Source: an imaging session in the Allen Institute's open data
# In a still mouse, gratings quieten the inhibitory cells of visual cortex and set them beating at 4 to 6 Hz

A strong visual stimulus is expected to recruit inhibition: more input arrives, and the inhibitory neurons work harder to contain it. In this patch of primary visual cortex, while the mouse sat still, they did two other things. Almost nine in ten became less active during a high-contrast grating. And the grating often set the inhibitory network pulsing in unison, four to six times a second, from just under the surface to 350 µm down.

The pulsing did not copy the stimulus, yet the stimulus set its tempo to within about 0.2 Hz. It never appeared while the mouse ran, or during its one long rest in front of an empty screen. All the measurements below come from one hour in one mouse. Other people's results and my own guesses are marked as such.

## The circuit and the experiment

Cortical inhibitory neurons release GABA and belong to a few families. Parvalbumin (PV) cells inhibit the bodies of excitatory neurons. Somatostatin (SST) cells inhibit dendrites and most other inhibitory cells. VIP cells mainly inhibit SST cells, and neurogliaform cells spread slow inhibition through the uppermost layers. In this mouse, a male of six and a half months, the fast calcium indicator jGCaMP8s was targeted to all of these families together. No cell's family is known.

A two-photon microscope followed 477 active cell bodies in a column 400 µm wide, at eight depths from 36 to 350 µm, roughly layer 1 to the top of layer 4. Their activity is given as ΔF/F, the percentage rise in fluorescence above baseline. The microscope also recorded the neuropil, the mesh of labelled inhibitory axons and dendrites between the cells. Each depth was sampled 9.5 times a second, but pairs of depths took turns, so a signal common to the column could be followed 38 times a second. That is what made the rhythm measurable.

The mouse had no task and was free to run on a disc, which it did for 16% of the time. It saw 1,094 gratings, each drifting for two seconds in one of eight directions and followed by one second of grey. Two blocks varied contrast from 5 to 80%, at a drift rate of one cycle per second (1 Hz). Two others varied drift rate from 1 to 15 Hz, at 80% contrast. Six minutes of grey screen divided the session, and an occasional trial had no grating. The logged grating times ran 20 seconds ahead of the neural responses and were realigned. Which grating each trial showed was inferred from an ordered code and checked against the responses. Pupil size, eye movements and the mouse's earlier experience of gratings are unknown.

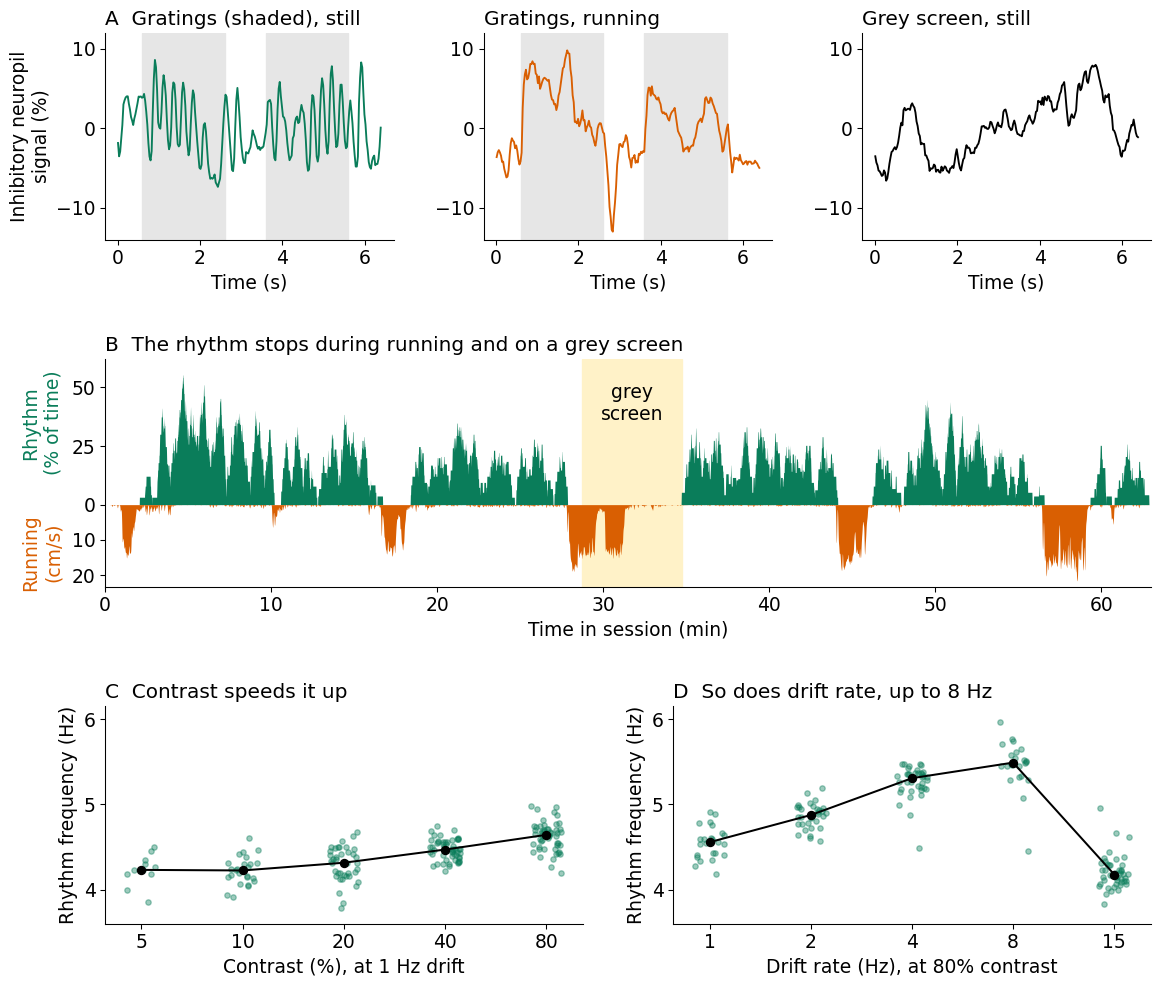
## 1. The rhythm came with gratings and a still mouse

The inhibitory neuropil broke into 488 bouts of oscillation, counting those that lasted at least 0.6 seconds (panel A shows a strong example). A typical bout ran for 0.9 seconds at 4.4 Hz and moved the fluorescence by 8% from trough to peak. The longest lasted 2.8 seconds. About half began as a grating appeared, and about one in eight as it vanished.

The rhythm occupied 19% of the time that the mouse sat still during the grating blocks. It accompanied 352 of 819 gratings seen at rest and none of 159 seen while running (panel B). It returned as movement died away. The first bout came 11 to 26 seconds after each of the six runs that ended during gratings, but the mouse kept shuffling for much of that time. Counted from the latest small step, the wait was never more than eight seconds.

Stillness alone was not enough here. The network produced no bout in 173 seconds of rest in front of the grey screen, and then produced one six seconds after the gratings resumed. That rest followed a long run, so lingering arousal could be to blame. But the rhythm was also virtually absent from 22 no-grating trials scattered among the gratings while the mouse was still.

Movement of the brain is an unlikely source. The disc was quieter during bouts than at other still times, most cells brightened together, and each cycle rose about twice as fast as it fell, as calcium signals do. Stray light from the screen would not stop when the mouse ran.

Electrical recordings have described visually evoked 3–5 Hz oscillations in the visual cortex of awake mice (Einstein et al., 2017) and tied such oscillations to the loop between thalamus and cortex (Nestvogel and McCormick, 2022). Other work finds that 5 Hz oscillations also occur occasionally on a blank screen (PMC12894671), and that they grow with familiarity and can arise in a model of cortex alone (PMC8018737). This is probably the same family of rhythms, seen in the inhibitory cells. My reading is that quiet wakefulness leaves the circuit ready to ring and a visual change strikes it. Movement might remove that readiness through arousal signals such as acetylcholine or noradrenaline, neither of which was measured.

## 2. The grating sets the tempo

The network beat faster for stronger gratings, from 4.2 Hz at 5–10% contrast to 4.6 Hz at 80% (panel C; each dot is a trial). It also beat more often, filling 6% of the grating time at the lowest contrast and 42% at the highest.

Drift rate had a larger effect on tempo (panel D). Gratings drifting at 1, 2, 4 and 8 Hz gave rhythms of 4.6, 4.9, 5.3 and 5.5 Hz. At 15 Hz the rhythm fell back to 4.2 Hz, as slow as for the faintest gratings. The circuit was therefore not following the passing stripes: a 4 Hz grating, close to its natural frequency, pushed it further away, to 5.3 Hz. The tempos found in the first half of the session predicted 81% of the trial-to-trial variance in tempo in the second half.

Whether the network rang depended on context, while its tempo hardly did. One grating, 80% contrast at 1 Hz, appeared in both kinds of block. The rhythm filled 42% of its duration among weaker gratings and only 21% among equally strong, mostly faster ones, but ran at 4.6 Hz in both. At 8 and 15 Hz the rhythm mostly died within the first second.

A plausible mechanism is an oscillator whose silent phase ends sooner when it receives more steady excitation. Tempo would then report the strength of the incoming drive, and the fall at 15 Hz would mean that the input pathway responds poorly to such fast motion. This is a guess, and one result limits it: the 15 Hz grating still suppressed the cells strongly (finding 4). Tempo and suppression cannot both be simple readouts of the same drive.

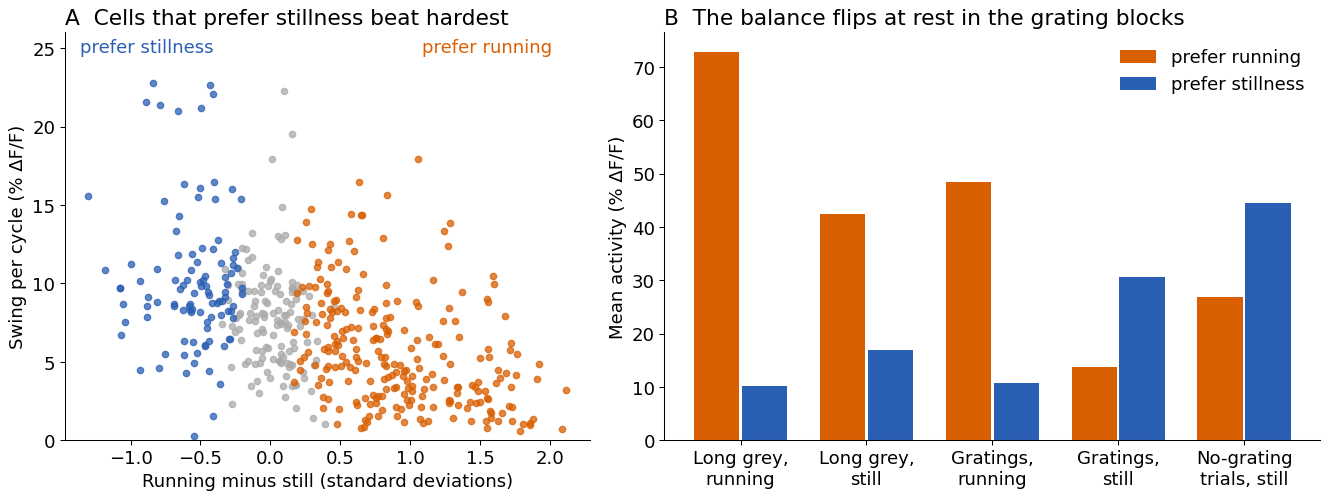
## 3. Cells that prefer stillness beat hardest

The cell bodies took part in the rhythm. Even with all the surrounding neuropil signal subtracted, 69% oscillated in step with it and only about 3% against it. The median cell swung by 7% ΔF/F per cycle, and a cell's swing was much the same in both halves of the session (correlation 0.93).

A cell's response to running predicted its swing. During the grating blocks, running raised activity in 273 cells (57%) and lowered it in 104 (22%), with a continuum in between. The cells that preferred stillness swung by 9.7% per cycle and those that preferred running by 5.4% (panel A; rank correlation across all cells −0.53).

The balance between these groups flipped with the mouse's state (panel B). With the mouse running in front of a grey screen, the running cells averaged 72% ΔF/F and the stillness cells 10%. With the mouse at rest during the grating blocks, they averaged 14% and 30%. Groups chosen from the first half of the session showed the same flip in the second.

The flip did not need the rhythm: the stillness cells also led on no-grating trials at rest, by 44% to 27%. They sank gradually during a run and took a minute or two to recover, which may partly explain their low activity during the rest on the long grey screen. For an identical grating at rest, the rhythm went with only about 4 points more activity in the stillness cells and 3 points less in the running cells. It seems to ride on a slower change in which cells are most active.

Bugeon and colleagues (2022; PMC9279161) identified inhibitory cells by their gene expression. They found putative PV basket cells and some neurogliaform cells most active in a resting state that oscillated spontaneously, and most VIP cells most active during running. As here, the types that preferred running were least locked to the oscillation, though their microscope was too slow to give its frequency. By analogy, the stillness cells here may be PV and neurogliaform cells that receive a volley of excitation on each cycle, and the running cells may include many VIP cells driven by arousal.

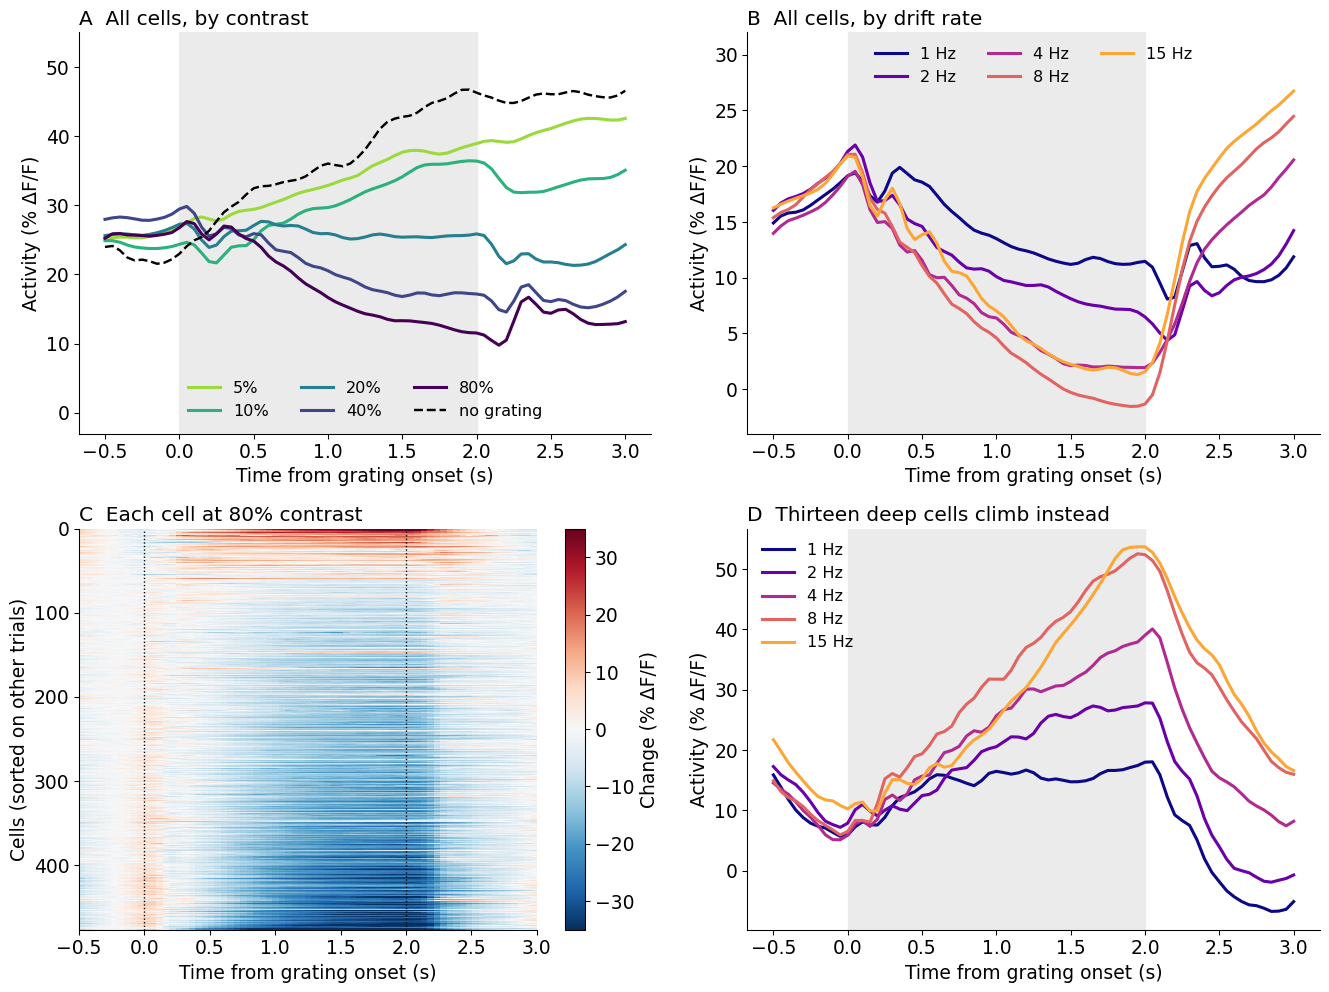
## 4. Strong gratings turn most inhibitory cells down

With the mouse at rest, 80% contrast gratings, taking all drift rates together, suppressed 418 cells (88%) and excited 35 (7%), comparing the grating's last second with the grey just before it (panel C). Suppression dominated at every depth. At 36 µm, in layer 1, 48 of 49 cells were suppressed and none was excited.

The population fell steadily with contrast (panel A). Its mean activity was 42% ΔF/F on trials without a grating, 34% at 10% contrast, 26% at 20% contrast and 14% at 80% contrast. Faint gratings seemed to excite about 70% of cells, but activity rose at least as much when no grating came. Most of those cells were probably just recovering from earlier gratings.

Fast drift suppressed more deeply (panel B). Within the drift-rate blocks, a 1 Hz grating suppressed 66% of cells and an 8 Hz grating 92%. At 8 Hz the population took about 0.65 seconds to fall halfway, and came halfway back within 0.3 seconds of the grating's end. After a 1 Hz grating it stayed low for the whole second of grey.

Suppression did not depend on the rhythm, since 87% of cells were suppressed on trials with no bout. It held in both halves of the session, in 84% of cells after subtracting the entire neuropil signal, and in 72% when judged by estimated firing. The rebound is too quick to be explained easily by blood vessels dimming the image. Averaging over gratings does hide some excitation: 16–25% of cells were excited by their own best direction and range of drift rates on held-out trials.

Running added an early burst. In its first 0.6 seconds, a strong 1 Hz grating excited 59% of cells during running, against 21% at rest. By their last second, strong gratings had suppressed 58% of cells in the running mouse and excited 17%, with an average drop less than half that at rest. But the one-second gap used for comparison is too short for recovery. Measured against the long grey screen, strong gratings lowered the population by about 28 points of ΔF/F in both states.

High-contrast gratings are known to suppress VIP cells, but they typically excite SST cells (Millman et al., 2020; PMC7591255), and Bugeon and colleagues found most inhibitory families predominantly excited by half-second gratings. VIP cells are a minority and cannot make up 88% of this population. One explanation is that a prolonged, strong grating lowers the activity of the local excitatory network, so that inhibitory cells lose their main source of drive. Another is that a few inhibitory cells silence the rest. Excitatory cells were not recorded, so the first idea is untested. The second has some candidates.

## 5. A few deep cells climb while the rest fall

Slow, strong gratings, at 1–2 Hz, excited 62 cells, scattered through the column. They made up 4% of cells at 36 µm and 27% at 350 µm, but there was no steady trend in between, and the difference depended on subtracting the neuropil. Fast gratings, at 8–15 Hz, excited only 21 cells, most of them deep.

Thirteen of those 21 behaved alike (panel D). Their average activity climbed for the full two seconds, reaching half its final height after about one second, and climbed about four times as far for fast drift as for 1 Hz. All thirteen lay at 209 µm or deeper, seven of them at 251 µm; none of the 245 shallower cells qualified. They also fluctuated together from trial to trial, with a mean correlation of 0.55 against 0.23 among suppressed cells. All thirteen brightened during the last second even without subtracting the neuropil, although only six clearly exceeded their starting brightness, so the size of the climb is uncertain in the others.

SST cells are known to be recruited late, because the excitatory synapses onto them strengthen with repeated use (PMC10601374), and they inhibit other inhibitory cells. It is tempting to see these thirteen as SST cells imposing the suppression. The evidence for that is weak. On trials when they responded more, the suppressed cells were only slightly lower (correlation −0.17), and even that sign reversed with the neuropil left in. Raising the contrast of a slow grating deepened the suppression without raising their response, and the population fell before they had climbed far. They may help sustain suppression during fast motion, but they are unlikely to be its only cause.

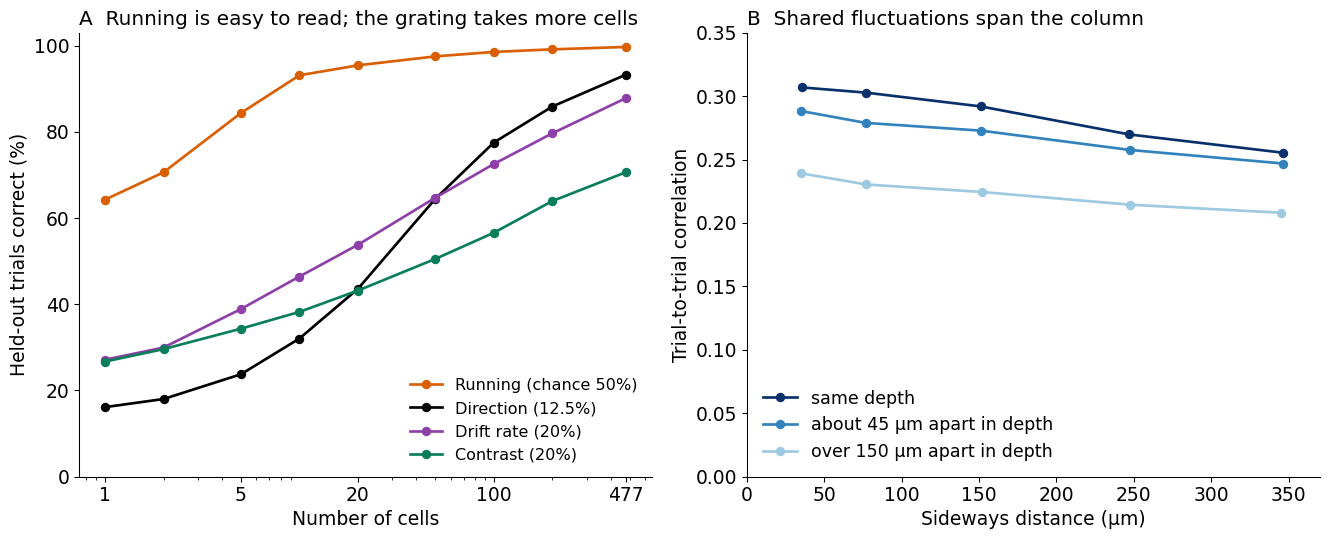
## 6. Ten cells report running; direction takes a hundred

The activity of ten randomly chosen cells told running from rest with 93% accuracy on held-out trials (panel A). The grating was spread more thinly. For slow gratings of at least 20% contrast, 20 cells identified the direction on 44% of trials, 100 cells on 78% and all 477 on 93%, where chance is 12.5%. Of the 37 remaining errors, 36 named the exactly opposite direction, so the population almost never mistook the orientation of the stripes. All cells together identified drift rate on 88% of trials and contrast on 71%, against a chance level of 20%.

Suppressed cells were still informative. Thirty cells excited by slow gratings did better than thirty suppressed cells, 75% against 49%, but the suppressed cells together reached 89%. The neuropil also carried direction (81%), yet the cells kept 90% accuracy once its contribution was removed. Inhibitory cells probably inherit weak biases from the excitatory cells they pool, and those biases survive when overall activity falls.

The rhythm blurred this code only modestly. For matched gratings it cost groups of 50 cells about 8 percentage points. The full population still scored 91% on trials with the rhythm.

## 7. Fluctuations span the column, and the beat peaks first at 250 to 300 µm

Across repeats of the same grating at rest, pairs of cells rose and fell together with a mean correlation of 0.25 (panel B). Distance mattered little. At one depth, the correlation fell from 0.31 for cells within 50 µm to about 0.26 for cells over 300 µm apart. It fell from 0.28 within a depth to 0.22 across more than 200 µm of depth. The sideways decline also held between depths, so light spilling between neighbours does not explain it. Direction preferences were hardly more local: the tuning of neighbours correlated at 0.32 and that of distant cells at 0.25, falling to 0.10 and 0.03 once the signal common to all cells was set aside. Most of what these cells share is probably a common input reaching the whole column.

The rhythm did have a vertical order. Its swing was 10% ΔF/F at 350 µm and 6% at 36 µm. In pairs of depths imaged at the same instant, cells at 251 and 295 µm peaked about 12 milliseconds before cells at 122 and 79 µm, whereas cells at 350 µm led those at 36 µm by only about 5. Across the column, the peak came first at 251–295 µm, about 12 milliseconds later at 350 µm and about 17 milliseconds later at 36 µm.

That could reflect a volley arriving near the bottom of layer 3 and spreading both ways. The thalamus delivers input there, but it should also reach the deepest cells early, and they lagged. Faster calcium signals in the cell types at 251–295 µm would give the same result, so the lead is a hint about the rhythm's origin and no more. Recording thalamus and excitatory cells together during these gratings would show where the beat starts and what sets its tempo.

